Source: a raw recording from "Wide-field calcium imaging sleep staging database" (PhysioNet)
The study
A collection of GCaMP recordings from 12 mice at 16.81 Hz, each 10 s epoch scored by the authors as wake, NREM sleep, REM sleep or artefact. As its title says, it was assembled for sleep staging from wide-field calcium imaging.

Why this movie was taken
It is one minute of one recording of mouse Ms5, picked to include a change of scored state if there was one, not for what it shows. The whole dorsal cortex is imaged live through the calcium sensor GCaMP; single cells are not resolved. The authors' scores for the six 10 s epochs are awake, awake, awake, NREM sleep, awake, awake. No stimulus is mentioned; the GCaMP version and mouse line are not given. Single panel, front of the brain apparently up, black outside the brain. Mid-grey is baseline, white +1.9%, black -1.9%, one contrast throughout. The 504 frames cover 0 to 60 s, about 0.12 s apart, each the mean of 2 and enlarged 4-fold. Scale not recorded. The whole-brain mean appears to have been removed, so shared slow waves are hidden and regions can look opposed.

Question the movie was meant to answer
How is calcium activity distributed across the dorsal cortex over this minute, and does its pattern differ between epochs scored as different states?

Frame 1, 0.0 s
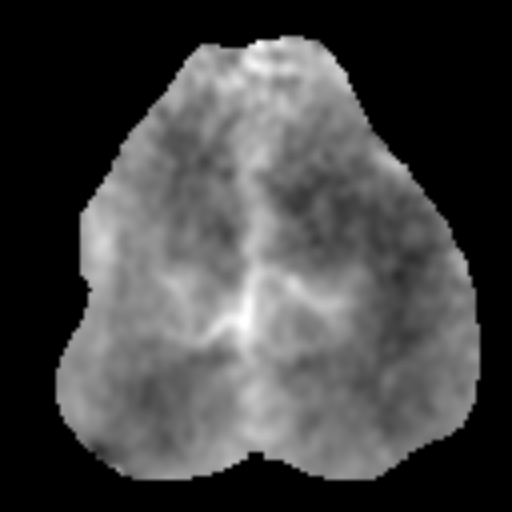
The mouse's dorsal cortex is a sheet of connected areas: motor toward the front, somatosensory behind and lateral to it, retrosplenial along the midline, visual at the back. When neurons fire, calcium enters and GCaMP brightens, so each point pools the activity of many cell bodies and the surrounding neuropil. In other work, wakefulness brings shifting, regionally distinct activity as the animal moves and senses, while in NREM sleep neurons tend to alternate together between active and silent periods, often as slow travelling waves. The minute tests whether such a change accompanies the one epoch scored as NREM. Because the shared signal has been removed, darker means below the brain-wide average, not silent.

The cortex is now in an epoch scored awake. Frontal cortex, probably motor, sits below average on both sides; in the apparent right hemisphere the low is deeper and runs on through lateral somatosensory to posterolateral cortex, while left somatosensory cortex is near or above average. Part of visual cortex is also mildly low, more on the left. The strongest signal follows the midline and thin side branches, the layout of the sagittal sinus and its draining veins. This probably reflects blood volume or oxygenation, imperfectly corrected, or slight motion, rather than neuronal firing. One frame cannot show a state.

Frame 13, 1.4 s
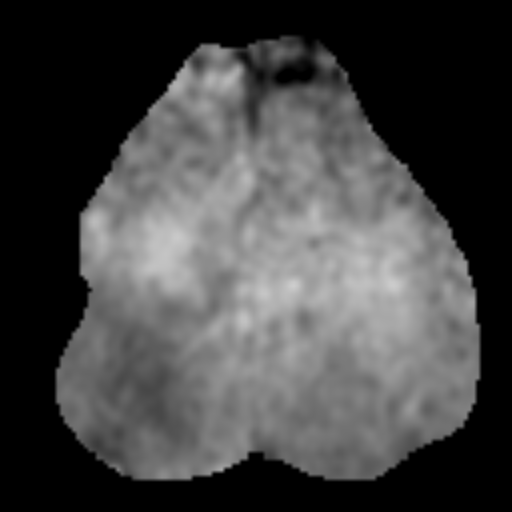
Somatosensory cortex becomes active on both sides within about a second, still in the epoch scored awake, but from different starting points. Right lateral somatosensory cortex climbs from about 0.8% below the brain-wide average to 0.6% above it; recovery starts in parietal cortex near the midline, and the low zone shrinks to a lateral frontal-parietal strip by 0.7 s and is mostly gone by 1.2 s. Left somatosensory cortex was never low: a compact patch there rises from near average to about 0.9% from 1.0 s, while the visual area behind it sinks further. Local populations probably raised their firing together through thalamic and callosal input, perhaps around a movement or whisking, though behaviour is not shown.

The venous pattern fades as this cortex recovers. Besides blood changes, vessels with little GCaMP may simply have stood out while surrounding cortex was low. The brain's front end, probably the olfactory bulbs, behaves differently: from 0.5 s a sharply bounded low spreads across its right side and down the anterior midline, more like blood or motion over a sinus than firing.

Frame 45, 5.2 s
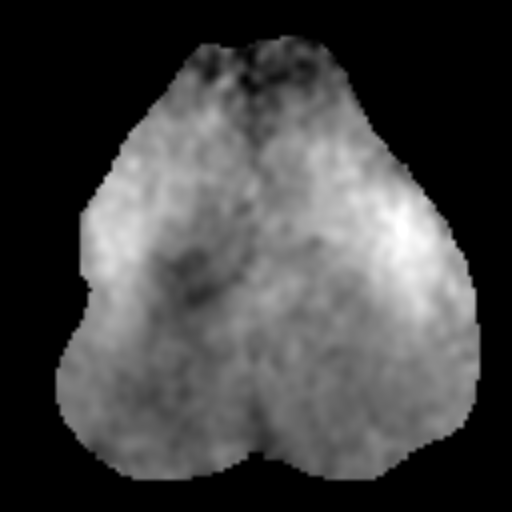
Lateral somatosensory cortex fires in a fresh, two-sided burst at the end of this interval, after the previous activation has died away, all within the epoch scored awake. The left somatosensory patch peaks near 2.0 s, revives more weakly near 3.3 s together with left frontal cortex, and fades by 3.9 s, while a low in right posterolateral parietal cortex deepens to about 3.3 s and then weakens. By 4.3-4.7 s the map is among the flattest of the minute, with faint lateral rims and a mildly raised posterior midline. By 5.2 s both lateral bands, probably whisker and face cortex, are well above average, the right more strongly. A rise within about half a second suits synchronous firing better than slower blood flow; thalamic input and callosal links probably recruit both sides, perhaps during whisking.

Left medial parietal cortex was already low at 4.7 s, so mean removal may deepen its dip but does not fully explain it. The low over the probable olfactory bulbs, nearly gone by 3.9 s, returns with this burst, hinting at movement-related brain shift or blood change.

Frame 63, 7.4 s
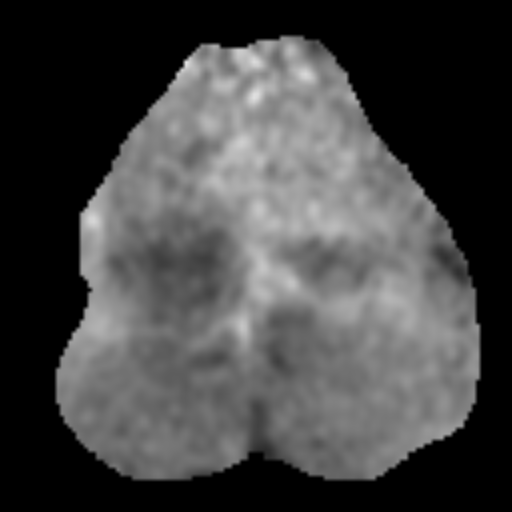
The two-sided somatosensory burst peaks and then spreads forward and medially, probably into motor cortex, before dying away, still within the epoch scored awake. Both lateral bands are strongest near 5.7 s, the right reaching the top of the display range. Over the next 0.7 s right lateral somatosensory cortex falls by a third while right motor cortex doubles, from about 0.4% to 0.9%, turning the burst into a diagonal band from lateral parietal to frontal cortex. Right motor cortex therefore peaks later rather than merely decaying later, as somatosensory-to-motor projections could produce, although a shared input with different delays would look the same; left motor cortex shows no such late rise. By 7.0 s little remains; this slower fall probably combines waning firing with calcium clearance and GCaMP decay.

Visual cortex dips during the peak and returns toward average as the burst fades, as mean removal would produce. By 7.4 s, however, somatosensory-parietal cortex itself is low on both sides, more broadly on the left, probably reflecting reduced firing or delayed blood absorption. Midline veins stand out again alongside it, and the front-end low has reversed, favouring a blood or motion contribution there.

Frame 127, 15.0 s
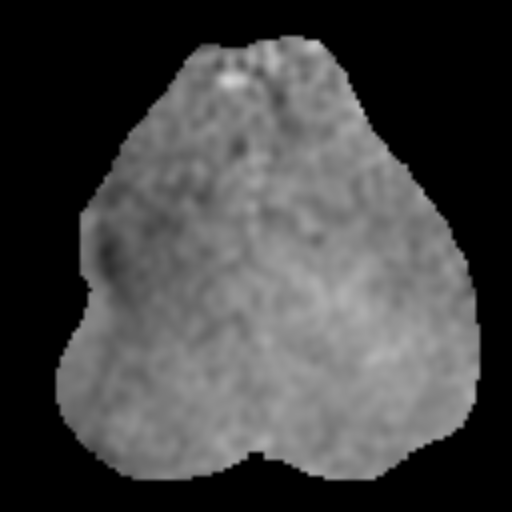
Signal at the brain's front end surges for about two seconds, then left somatosensory cortex fires on its own; the score stays awake across the 10 s epoch boundary. Near 8.7 s the whole front end exceeds the display range, with a sharp transverse edge spanning both sides. That edge suggests the olfactory bulbs, which comparable recordings include at the front of the field (PMC5648115); sniff-driven firing is possible, but movement or blood change remains plausible. The signal has largely collapsed by 9.9 s and is strongly reversed by 11.9 s.

During the surge, motor and somatosensory cortex lie low on both sides, only partly explained by mean removal, since frontal lows outlast it. By 11.2 s medial parietal and retrosplenial cortex rises across the midline while lateral frontal cortex stays low, probably an exchange between sensorimotor and midline networks. Left posterolateral cortex, probably whisker area, then peaks at about 1.1% near 11.9 s with almost nothing on the right, and the left activity moves forward, reaching lateral somatosensory cortex near 12.2 s and motor cortex near 12.5 s. Such a one-sided forward sequence suits local corticocortical recruitment. Left somatosensory cortex falls below average by 13.7 s and its low lies farther laterally at 15.0 s, while right parietal cortex is slightly raised.

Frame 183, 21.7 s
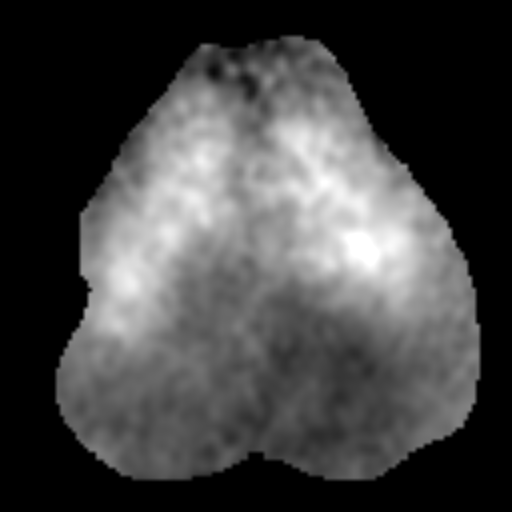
Activity sweeps forward from posterior to sensorimotor cortex over one to two seconds, ending a quiet stretch; the epochs on both sides of 20 s are scored awake. Until 18.4 s the areas differ only weakly: left somatosensory cortex recovers by 16.1 s, lateral frontal cortex rises briefly near 16.5 s, more on the left, and left visual cortex dips around 17.3-18.4 s. By 19.4 s sensorimotor cortex is below average on both sides. Right posterolateral and parietal cortex rises first, near 19.8 s, and left parietal and visual cortex follows at 20.1-20.6 s. Between 20.6 and 21.7 s the centre of the raised zone shifts forward by about a third of the cortex's length on the left and by less on the right, whose shift began earlier, passing through parietal cortex until an oblique motor-to-somatosensory band is high in each hemisphere and posterior cortex is low, most deeply on the right.

This continuous passage favours successive recruitment of neighbouring areas over a jump between two separate networks, though it is slow for direct corticocortical conduction, and arousal or movement may pace it. Mean removal probably exaggerates the opposition.

The posterior midline sinus is dark at 20.6 s beside raised cortex, the reverse of its earlier contrast, supporting vessels with little GCaMP standing out against changing neighbours.

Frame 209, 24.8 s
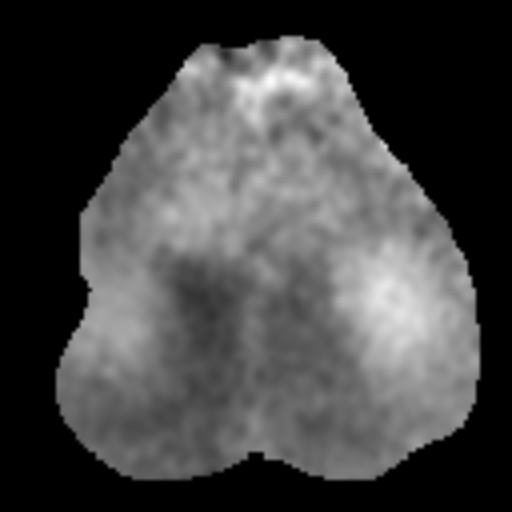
Motor and somatosensory cortex fires in a repeated, two-sided surge, then activity contracts to lateral somatosensory cortex, still in an epoch scored awake. The oblique bands weaken at 22.8 s, especially over motor cortex, then rebound by 23.3 s to the top of the display range, most broadly on the left. This recruitment could accompany successive movements; a drowsy slow rhythm is also possible, but two peaks about a second apart cannot establish one.

Visual cortex is lowest at the 23.3 s peak, as mean removal would exaggerate, yet it stays low at 22.8 s when the bands have weakened, so it probably has reduced activity of its own.

After the bands fade, motor cortex is near average by 24.8 s, while a posterolateral patch, probably whisker cortex, is raised on both sides, more strongly on the right. Medial parietal cortex is now lowest, especially on the left. A branching signal behind the olfactory bulbs resembles veins or a sinus, favouring blood or motion there.

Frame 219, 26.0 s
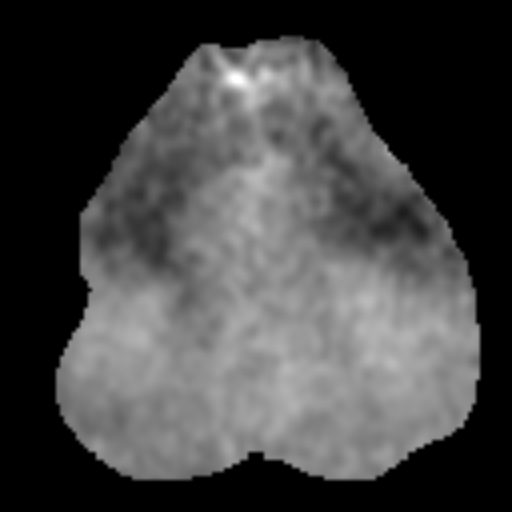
Whisker cortex makes one more short push and then falls quiet, while lateral frontal-somatosensory cortex ahead of it drops below average on both sides, still in an epoch scored awake. The right patch peaks at 25.0 s and fades in place over the next second; the left is weaker throughout and fades less. The patches do not travel, so this looks like local firing winding down, with calcium clearance and GCaMP decay stretching the tail.

The anterior-lateral lows, probably mouth and forelimb cortex with adjacent motor cortex, emerge by 25.4 s and are deepest at 26.0 s. They deepen while the patches weaken, so subtracting a mean raised by whisker cortex does not explain them. Reduced firing is likely, though blood absorption trailing the 23.3 s surge could contribute.

Medial parietal cortex returns toward average, first on the right, and visual cortex also recovers, ending the earlier front-to-back opposition. Midline motor cortex stays slightly raised.

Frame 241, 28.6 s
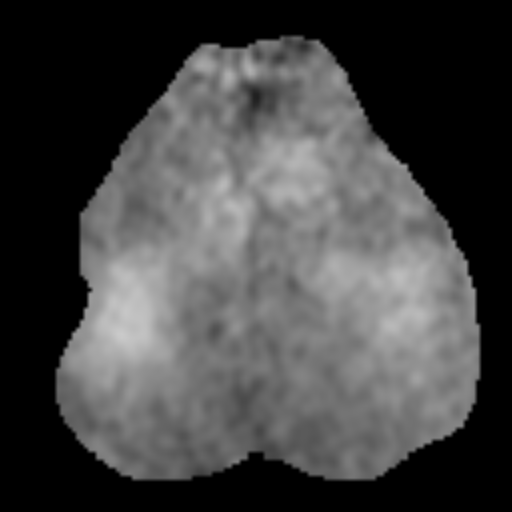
Posterior cortex takes over while sensorimotor cortex is quiet, and then somatosensory areas re-engage one after another, late in the last awake-scored epoch before the one scored NREM. Visual cortex rises on both sides to about 0.4-0.7% near 27.0 s, slightly more on the right, as lateral frontal-somatosensory lows persist through 27.3 s, the left reaching farther back and toward the midline. Mean removal may exaggerate this opposition. As the lows break up, a small medial patch on the right, probably limb or trunk cortex, is active by 27.4-27.8 s. Left whisker cortex follows by 28.1 s, peaks near 28.4 s at about 1% and is already easing at 28.6 s, when right posterolateral cortex is also raised, more diffusely. Medial motor cortex is raised too, clearest on the right.

This staggered recovery suggests local thalamic and corticocortical recruitment rather than one synchronous wave, though hidden shared activity prevents ruling out early drowsiness. The earlier lows' slow clearing fits reduced firing, perhaps with trailing blood absorption.

The midline sinus darkens from 27.8 s, while the compact olfactory-bulb signal disappears by 28.6 s; blood or motion probably contributes to both.

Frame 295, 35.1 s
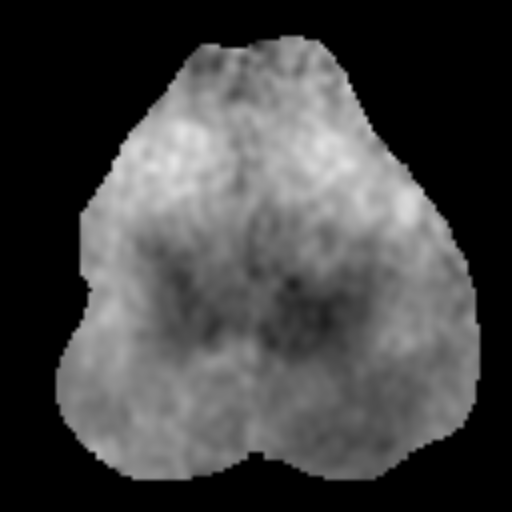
The cortex crosses into the epoch scored NREM at 30 s without an obvious switch, and local activity later passes from right sensorimotor to left visual cortex. Motor and lateral somatosensory cortex rise modestly on both sides near 29 s and the map is nearly flat at 30 s. Left medial somatosensory-parietal cortex then dips about 1% near 30.7 s with motor cortex raised; right lateral sensorimotor cortex dips at 31.8 s, and the left medial low returns as an oblique band at 32.7-33.4 s. From 33.1 s two compact patches in right medial frontal and right limb or parietal cortex light up. Within about half a second left visual cortex joins, reaches about 1.6% near 34.2 s and holds until 34.6 s while right visual cortex stays below average; left medial sensorimotor cortex is also raised. Subtracting one brain-wide mean cannot create these left-right differences, so successive local bursts are likely.

By 35.1 s they have gone; motor cortex is high on both sides, and medial parietal cortex is low, most deeply on the right. Alternating local active and silent periods, as in other NREM recordings, could produce this, but awake-scored surges were as large. Dark sinuses at 34.0 s suggest blood or motion also contributes, unless they merely contrast with raised neighbours.

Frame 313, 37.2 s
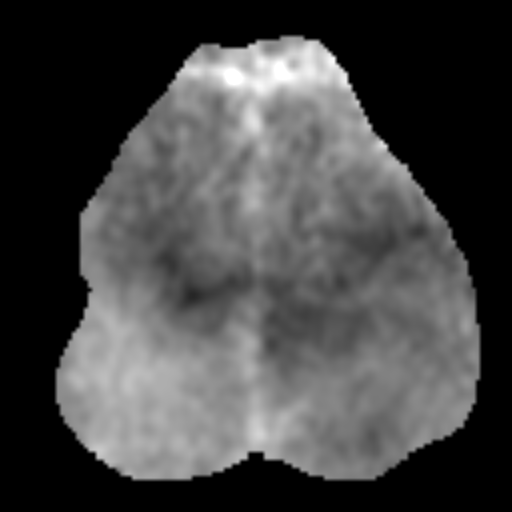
Motor cortex loses its surge within about half a second, while the medial somatosensory-parietal lows ease, lose their front part and then return, all inside the epoch scored NREM. Small medial patches, probably limb cortex, rise on both sides at 35.6-36.0 s where the lows had been, as right lateral somatosensory cortex dips; parietal cortex just behind recovers only about halfway before both regions sink again to about 0.6-0.8% below average by 37.2 s. Mean removal therefore does not explain the parietal low; reduced firing is likely, with lingering blood absorption possible. Left visual cortex rises in the same period, peaking near 36.2 s at about 1%, more weakly than at 34.0 s and again more than the right, and remains mildly raised. These local, staggered changes could be NREM active and silent periods, but two visual rises do not make a rhythm.

The olfactory bulbs brighten over about a second from 36.2 s, and the midline sinus stands out by 37.2 s as sensorimotor cortex falls. The bulbs could be firing with a sniff, but the sinus signal points to movement or blood. A similar bulb surge at 8.7 s was scored awake, so this one is no sign of sleep, and might accompany a brief arousal.

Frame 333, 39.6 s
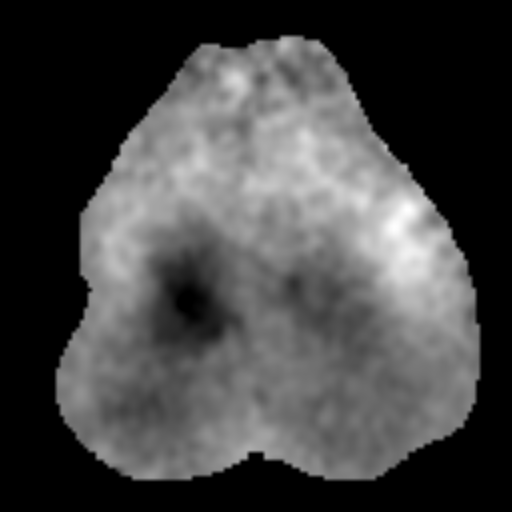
Sensorimotor cortex falls quiet and then fires strongly at the very end of the epoch scored NREM. The medial parietal lows fade by 38.4 s, so reduced activity there had lasted only a few seconds. At 38.8 s motor cortex on both sides and a right lateral somatosensory strip dip below average. By 39.6 s both have reversed: motor cortex is raised and right lateral somatosensory cortex, probably whisker or face area, nears the top of the display range, with a weaker rise on the left.

Left medial somatosensory-parietal cortex instead deepens from 38.8 s, its low shifting backward. It begins before the surge and far exceeds its right counterpart, so mean removal cannot fully explain it. A local silent period is possible, but so is blood absorption.

A dip followed by synchronous firing suits an NREM down-to-up transition, or arousal before the awake-scored epoch. The bulb and sinus signals wax and wane until 39.2 s, then collapse as the surge appears, leaving movement possible.

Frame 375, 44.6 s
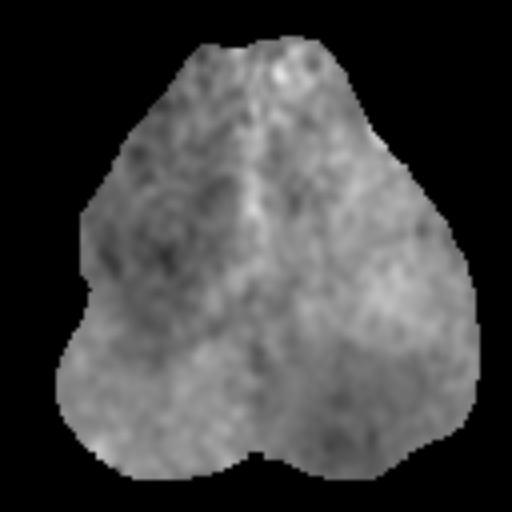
Sensorimotor cortex keeps firing in surges as the score returns to awake at 40 s, so the pattern that closed the NREM epoch crosses the boundary rather than ending there. The first surge peaks near 40.1 s, spreads over lateral frontal-somatosensory cortex, stronger on the right, and has mostly faded by 41.0 s. Motor patches on both sides and right posterolateral cortex, probably whisker area, are active again by 42.1 s, and lateral frontal bands follow on both sides at 42.4-42.7 s. The last surge, near 43.8 s, is mainly right-sided: a broad right motor-to-somatosensory band nears the top of the display range, while the left is raised only in motor cortex.

Medial somatosensory-parietal cortex, having partly recovered, drops deeply on both sides by 42.9 s; the right then largely recovers while the left lags, nearing average only by 44.6 s. Removing one mean cannot create that asymmetry, so locally reduced firing or unequal blood absorption is likely. Movement or lingering drowsiness could drive the repeats.

By 44.6 s the surge has collapsed, leaving left sensorimotor cortex slightly low. Posterior veins stay dark at 41.3 s beside nearly flat cortex, suggesting blood or motion rather than neighbour contrast alone.

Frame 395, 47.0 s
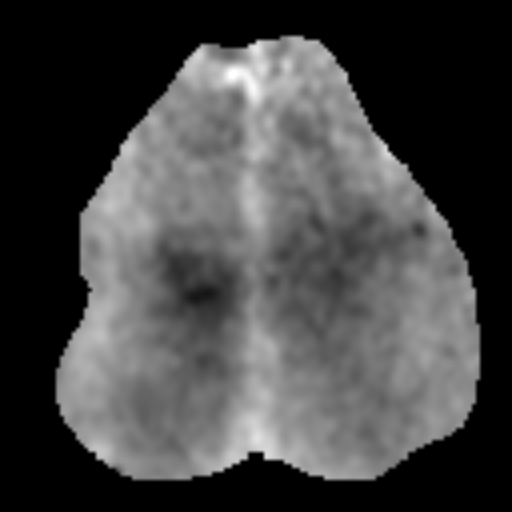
Posterolateral cortex on both sides, probably whisker area and perhaps auditory cortex, fires together for about a second and fades, still in an epoch scored awake. Left visual cortex rises briefly at 45.0 s, then the lateral patches take over, peaking near 45.8 s and waning by 46.6 s. Branching streaks within the right patch suggest that vessels shape some of its signal.

Lateral frontal-somatosensory cortex falls below average meanwhile; the left recovers by 47.0 s, but right lateral somatosensory cortex is still low. The same pairing of posterolateral activity with anterior-lateral lows appeared around 25-26 s, also about two seconds after a sensorimotor surge. Trailing blood absorption is possible, but the left low is as deep as the right although the preceding surge was mainly right-sided, and mouse blood changes usually trail activity by nearer one second (PMC7758068). Local quiet is at least as likely.

A compact midline spot peaks at 46.2 s, then gives way to a long midline signal as medial somatosensory-parietal cortex drops on both sides, deepest on the left. Retrosplenial firing could start it, but the final line, with bulb brightening, looks more like the sinus, through blood, motion or contrast with low neighbours.

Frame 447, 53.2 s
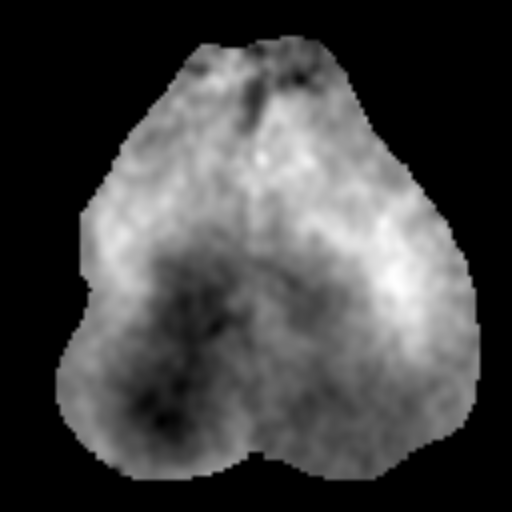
Sensorimotor cortex fires in small waves and then in a large two-sided surge, while medial somatosensory-parietal cortex stays low, most deeply on the left; the score stays awake across the 50 s boundary. That low, briefly near average around 45 s, deepens on both sides by 48.1 s, reaching the display floor on the left, then shrinks quickly, especially on the right. Lateral frontal-somatosensory cortex rises around it at 48.3-48.7 s, to about 1.1% on the left and 0.8% on the right, but lags the deepening, so the low may combine mean removal with real quiet, blood absorption, or an area left out of a hidden shared rise.

Motor cortex on both sides and right lateral somatosensory cortex, probably whisker or face area, are active together near 49.8 s. The right lateral patch then outlasts motor cortex, standing alone by about 50.5 s and fading by about 51.2 s, which suggests local input. It rises again from 52.3 s, and by 53.2 s an oblique motor-to-somatosensory band is active on both sides, stronger on the right, as in earlier awake surges and at the NREM epoch's end, so this pattern does not distinguish the states.

Left visual cortex meanwhile falls far below its right counterpart. Mean removal may deepen both lows but cannot create that asymmetry; reduced firing or unequal blood absorption could.

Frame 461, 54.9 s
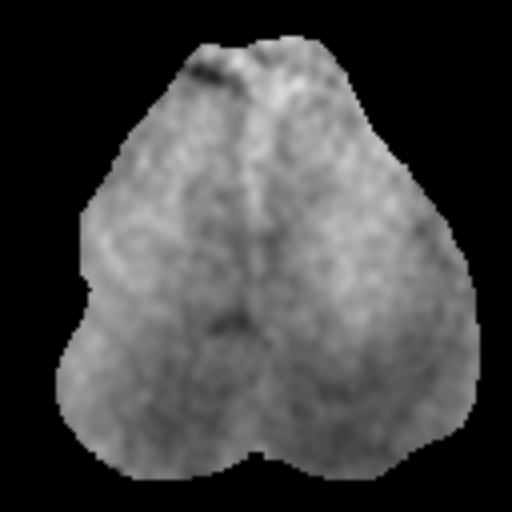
Sensorimotor cortex carries its two-sided surge to a peak and then lets it go, all within about 1.5 s of an epoch scored awake. Right lateral somatosensory cortex leads at 53.4 s; by 53.8 s motor cortex has joined and the oblique bands reach the display ceiling on both sides, consistent with somatosensory-to-motor recruitment. The signal fades from 54.0 s, shrinks to weak patches nearer the midline by 54.6 s, and is faint by 54.9 s. Such a large awake surge shows again that amplitude does not mark NREM.

Medial parietal cortex forms two compact lows, deeper on the left, that peak with the surge and largely clear with it. This timing argues against blood absorption trailing this surge; mean removal plus local quiet, or exclusion from a shared rise, fits better. Left visual cortex, however, is already recovering at the 53.8 s peak, so mean removal alone cannot explain its low. Right visual cortex ends slightly lower.

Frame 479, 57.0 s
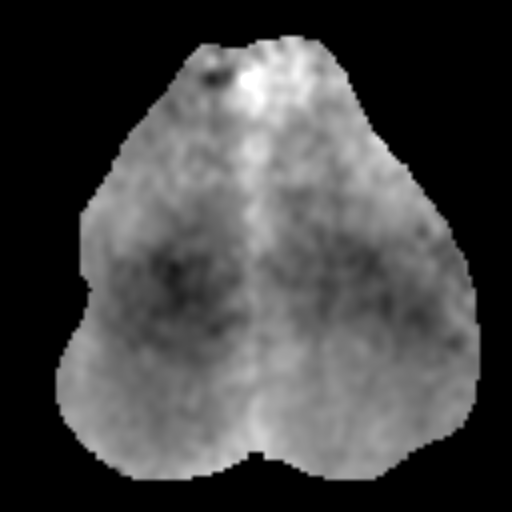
Medial somatosensory-parietal cortex drops below average on both sides two to three seconds after the last sensorimotor surge, still in an epoch scored awake. The surge's remnants and the visual lows first fade to a nearly flat map by 55.6 s. New lows are faint at 55.9 s; the left forms a compact focus by 56.3 s and broadens through 57.0 s, while the right is shallower and reaches farther laterally. Lateral frontal cortex is raised, mostly on the right, but only modestly and already weakening by 57.0 s as the lows persist, so mean removal is an incomplete explanation. Trailing blood absorption is possible, but blood changes in mouse cortex usually lag activity by about 0.6-1.5 s (PMC5648115, PMC7758068), these lows match the surge's oblique bands only partly, and earlier surges were not followed by lows at a fixed delay. Local quiet is therefore the likelier main cause.

The midline signal is already clear at 55.6-55.9 s beside nearly average cortex, so neighbour contrast alone does not produce it. Blood or motion in the sinus is likelier, perhaps with retrosplenial firing where the signal broadens posteriorly at 56.3 s. The olfactory bulbs brighten again by 57.0 s.

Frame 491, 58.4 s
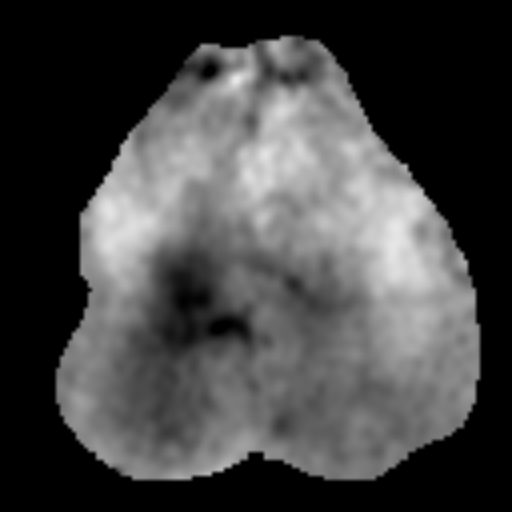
Lateral somatosensory cortex, probably whisker and face areas, becomes active on both sides within about a second, still in an epoch scored awake. The rise is visible by 57.7 s, and by 58.4 s it is broad, joined by medial motor cortex, mainly on the right. Shared thalamic input or a movement could recruit these areas together.

Left medial somatosensory-parietal cortex plunges from 57.7 s to the display floor by 58.2 s, faster than I would expect from blood absorption trailing the 53.8 s surge alone. Local quiet could add to that slower low, deepened by mean removal. The right low, however, has largely cleared by 58.4 s while lateral activity persists, so mean removal is not the whole cause. Left visual cortex is also mildly low.

Thin, sharply bounded dark streaks reach toward the midline from 58.2 s, resembling veins. The sinus and bulb signals peak near 57.5 s and then collapse as sensorimotor cortex activates, as near 39.6 s; movement or blood change probably contributes.

